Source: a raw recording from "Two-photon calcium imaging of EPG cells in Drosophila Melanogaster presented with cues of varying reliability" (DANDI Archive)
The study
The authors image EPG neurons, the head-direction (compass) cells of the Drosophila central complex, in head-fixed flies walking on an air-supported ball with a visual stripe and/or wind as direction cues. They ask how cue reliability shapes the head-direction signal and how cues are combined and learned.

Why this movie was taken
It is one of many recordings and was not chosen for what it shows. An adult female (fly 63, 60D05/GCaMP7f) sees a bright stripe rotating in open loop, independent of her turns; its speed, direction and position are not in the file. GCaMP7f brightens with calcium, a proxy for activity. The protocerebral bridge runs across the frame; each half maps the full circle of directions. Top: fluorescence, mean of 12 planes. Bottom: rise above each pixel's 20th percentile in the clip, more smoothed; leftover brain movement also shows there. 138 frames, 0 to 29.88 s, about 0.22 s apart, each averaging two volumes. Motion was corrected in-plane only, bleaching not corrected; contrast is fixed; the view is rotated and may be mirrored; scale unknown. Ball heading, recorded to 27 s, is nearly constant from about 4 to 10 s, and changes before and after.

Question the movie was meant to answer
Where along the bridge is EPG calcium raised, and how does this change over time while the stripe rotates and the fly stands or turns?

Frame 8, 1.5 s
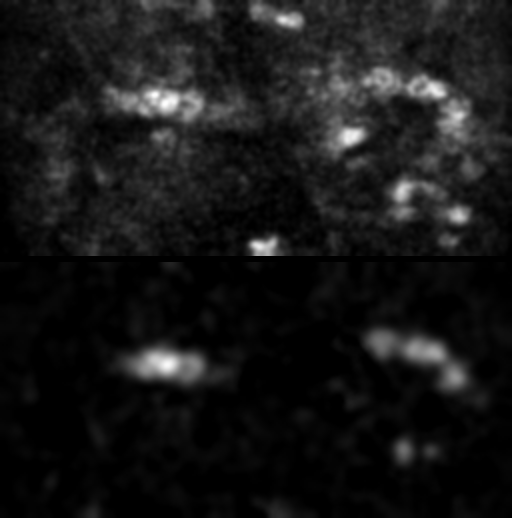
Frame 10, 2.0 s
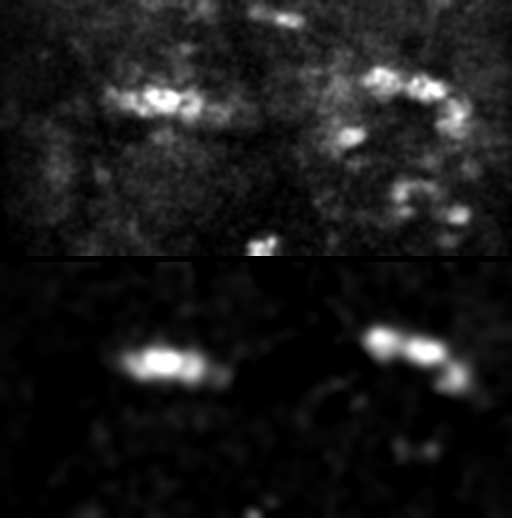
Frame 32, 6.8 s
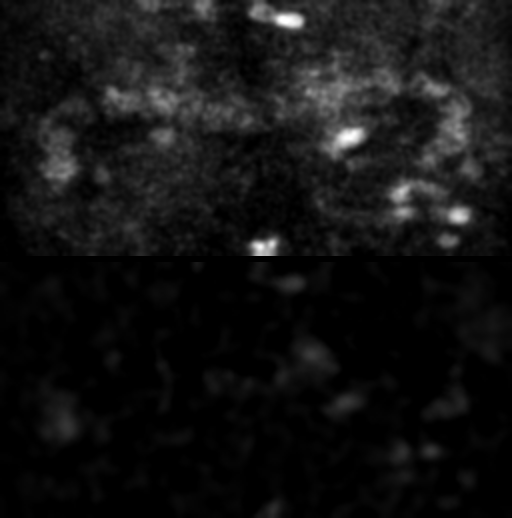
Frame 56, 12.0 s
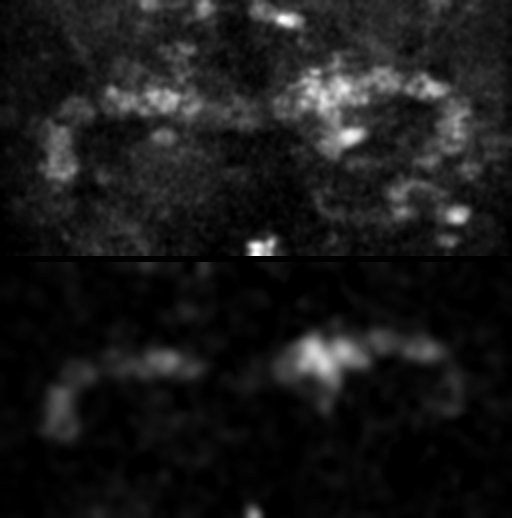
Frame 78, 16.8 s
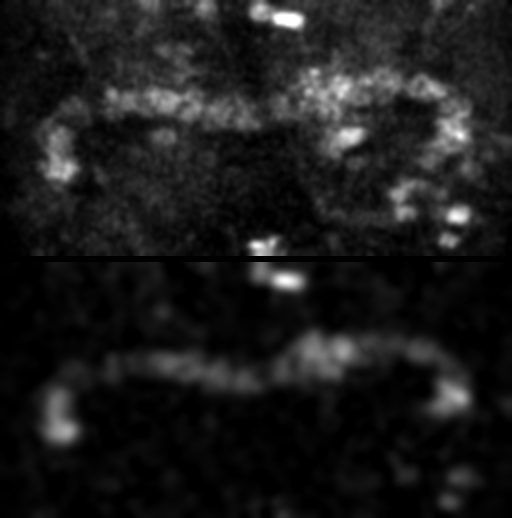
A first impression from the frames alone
As it recovers from near silence, the compass bump runs backward about half a lap, then reverses into the usual direction. Seen: at 10.0 s almost no rise remains. At 10.5 to 11.1 s GCaMP7f spreads outward on the right and inward on the left, both halves together and opposite to every resolved lap. The first pair leads again by 12.0 s. On the 10.9 s frame the rise is continuous from medial right into the arch, so glomeruli in between are recruited. Context: recorded ball heading swings only about 40 degrees here. Inference: a newly re-formed bump may first land at the wrong offset and take the shorter way to the stripe, or self-motion may briefly win over vision when walking restarts. It is a possible single-trial view of cue conflict being resolved.

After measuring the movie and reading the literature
Fly compass briefly turns backward, then rejoins stripe
As a fly's nearly silent compass signal came back while a stripe circled it, the activity travelled about 150 degrees the wrong way in about a second, turned round and rejoined the stripe, but the same fly does this in another recording with no silence before it.

EPG neurons hold the fly's sense of direction as a bump of activity that circles a ring; in the protocerebral bridge it appears twice, moving in parallel in both halves. Here a stripe circles the fly about every 1.94 s. The bump follows, fades almost to nothing while the fly stands from about 4 to 10 s, and returns as the ball moves again.

Two tests the cause needs, the stripe record and full-rate ball velocity, are absent. And the nearest check came out against a special recovery event: the same reversal occurs in another trial of this fly with no silence before it.

The observation is correct, one event in this movie. From 10.25 to 11.34 s the phase moves about +150 degrees in five steps against the usual sense, both halves agreeing, then retraces its path. Halfway, the glomeruli in between are brighter than either end while those of the usual route are at floor; the route score is the lowest of 15 such crossings. Image shifts are small. Averaging of planes and volumes cannot easily do it: 0 of 2000 simulated forward bumps with calcium decay, onset ramp and two-volume averaging ran backward that far. A cross-fade between two fixed places, which that simulation did not include, remains possible in part, since frame 51 is partly a mixture.

The offered explanation is not supported. The bump re-forms on the stripe's schedule, not at a wrong offset, and is back on schedule by 12.2 s. In the closed-loop control positive ball turns push the phase the other way, so the recorded +40 degrees should have helped the usual direction; a faster hidden turn cannot be excluded.

In rec_15982057 the stripe-locked sense is opposite. There, with a bright bump, the phase goes backward by 132 degrees at frames 114-119, turns, and is on schedule by frame 125. At that movie's own recovery no clear reversal is seen, so the link with recovery is 1 of 2. All four usable open-loop movies contain one backward run by the scan, though in the two followed at about 62 degrees per second it is gradual.

The simplest reading, inferred and not tested, is that a fast stripe excites two places about half a lap apart and the ring passes between them by the shorter arc, sometimes backward. Both fly-63 events fit this. The nearest work I opened models bumps that flow or jump to a newly driven place (PMC9286743). What is left as new is the backward passage under steady rotation with return to the same offset, in one fly. The passages I read of the source paper do not mention it; Extended Data Fig. 7 could not be seen.

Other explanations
1. Self-motion carries the bump (about 25%). Needed test, full-rate ball velocity, cannot be run. For: the main event coincides with restarted ball movement. Against: in the closed-loop control a positive ball turn moves phase negative (r -0.87, slope -1.08), so the recorded +40 deg from 10 to 11 s should push the bump forward; in the second fly-63 event the recorded heading barely changes (-115, -118, -105 at 24-26 s). One-second sampling can hide fast turns; the sign is carried over from another fly.
2. Re-forming at a wrong offset, then correction (about 5%). Against: on schedule at frames 48-49, and the second event has no re-forming.
3. Cross-fade between two places blurred by GCaMP7f and averaging (about 10%). Against: intermediate glomeruli are the peak at frame 51 and 0 of 2000 forward simulations reproduce it. For: frames 51-52 are part mixtures, and the simulation had a single bump, so it does not test two static places cross-fading.
4. Stripe reversed or jumped (about 4%). Needed test, the stripe record, cannot be run. Against: medial peaks keep their spacing across the event.
5. Brain movement or display (about 1%). Against: small shifts, both halves agree.

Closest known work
Nearest opened: PMC9286743 (passages only), a ring-attractor model of the fly compass in which the bump flows to near targets and jumps to far ones, changing over near 90 deg, which the paper says matches Kim et al. 2017. Same: input-driven relocation by flow or jump. Left as new: a flow-like backward passage of about 150 deg under a steadily rotating stripe, with return to the same offset. PMC12321575 (passages only): source study; closed-loop cue shifts sometimes followed, sometimes not; no within-second path in what I read. PMC5440168 (passages only): the two bridge bumps move in parallel, as here; about turning, not reversal. PMC4704792 and PMC6320684 could not be opened. Kim et al. 2017 known only through PMC9286743.

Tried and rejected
Winding per lap was unreliable: steps near 180 deg with a short vector give false laps. My first draft missed the rec_15982057 repeat and called a recovery-linked repeat 0 of 1; the scan in a check corrected that. The first rise of this movie (frames 5-8) cannot count as a third recovery case, as the vector is near zero at the crossing. The recovery in rec_15982057 (frames 37-46) shows no clear reversal: its frame 45.5 crossing follows that movie's usual route, while 42.3 is mixed. rec_15982060 frames 85-90 and rec_15982110 frames 4-12 pass the scan, but are gradual; rec_15982110 frames 30-44 is a backward half lap the scan missed because the vector falls below threshold (0.07). Open-loop ball-phase correlations were weak in every movie, though the same measure found the closed-loop coupling.

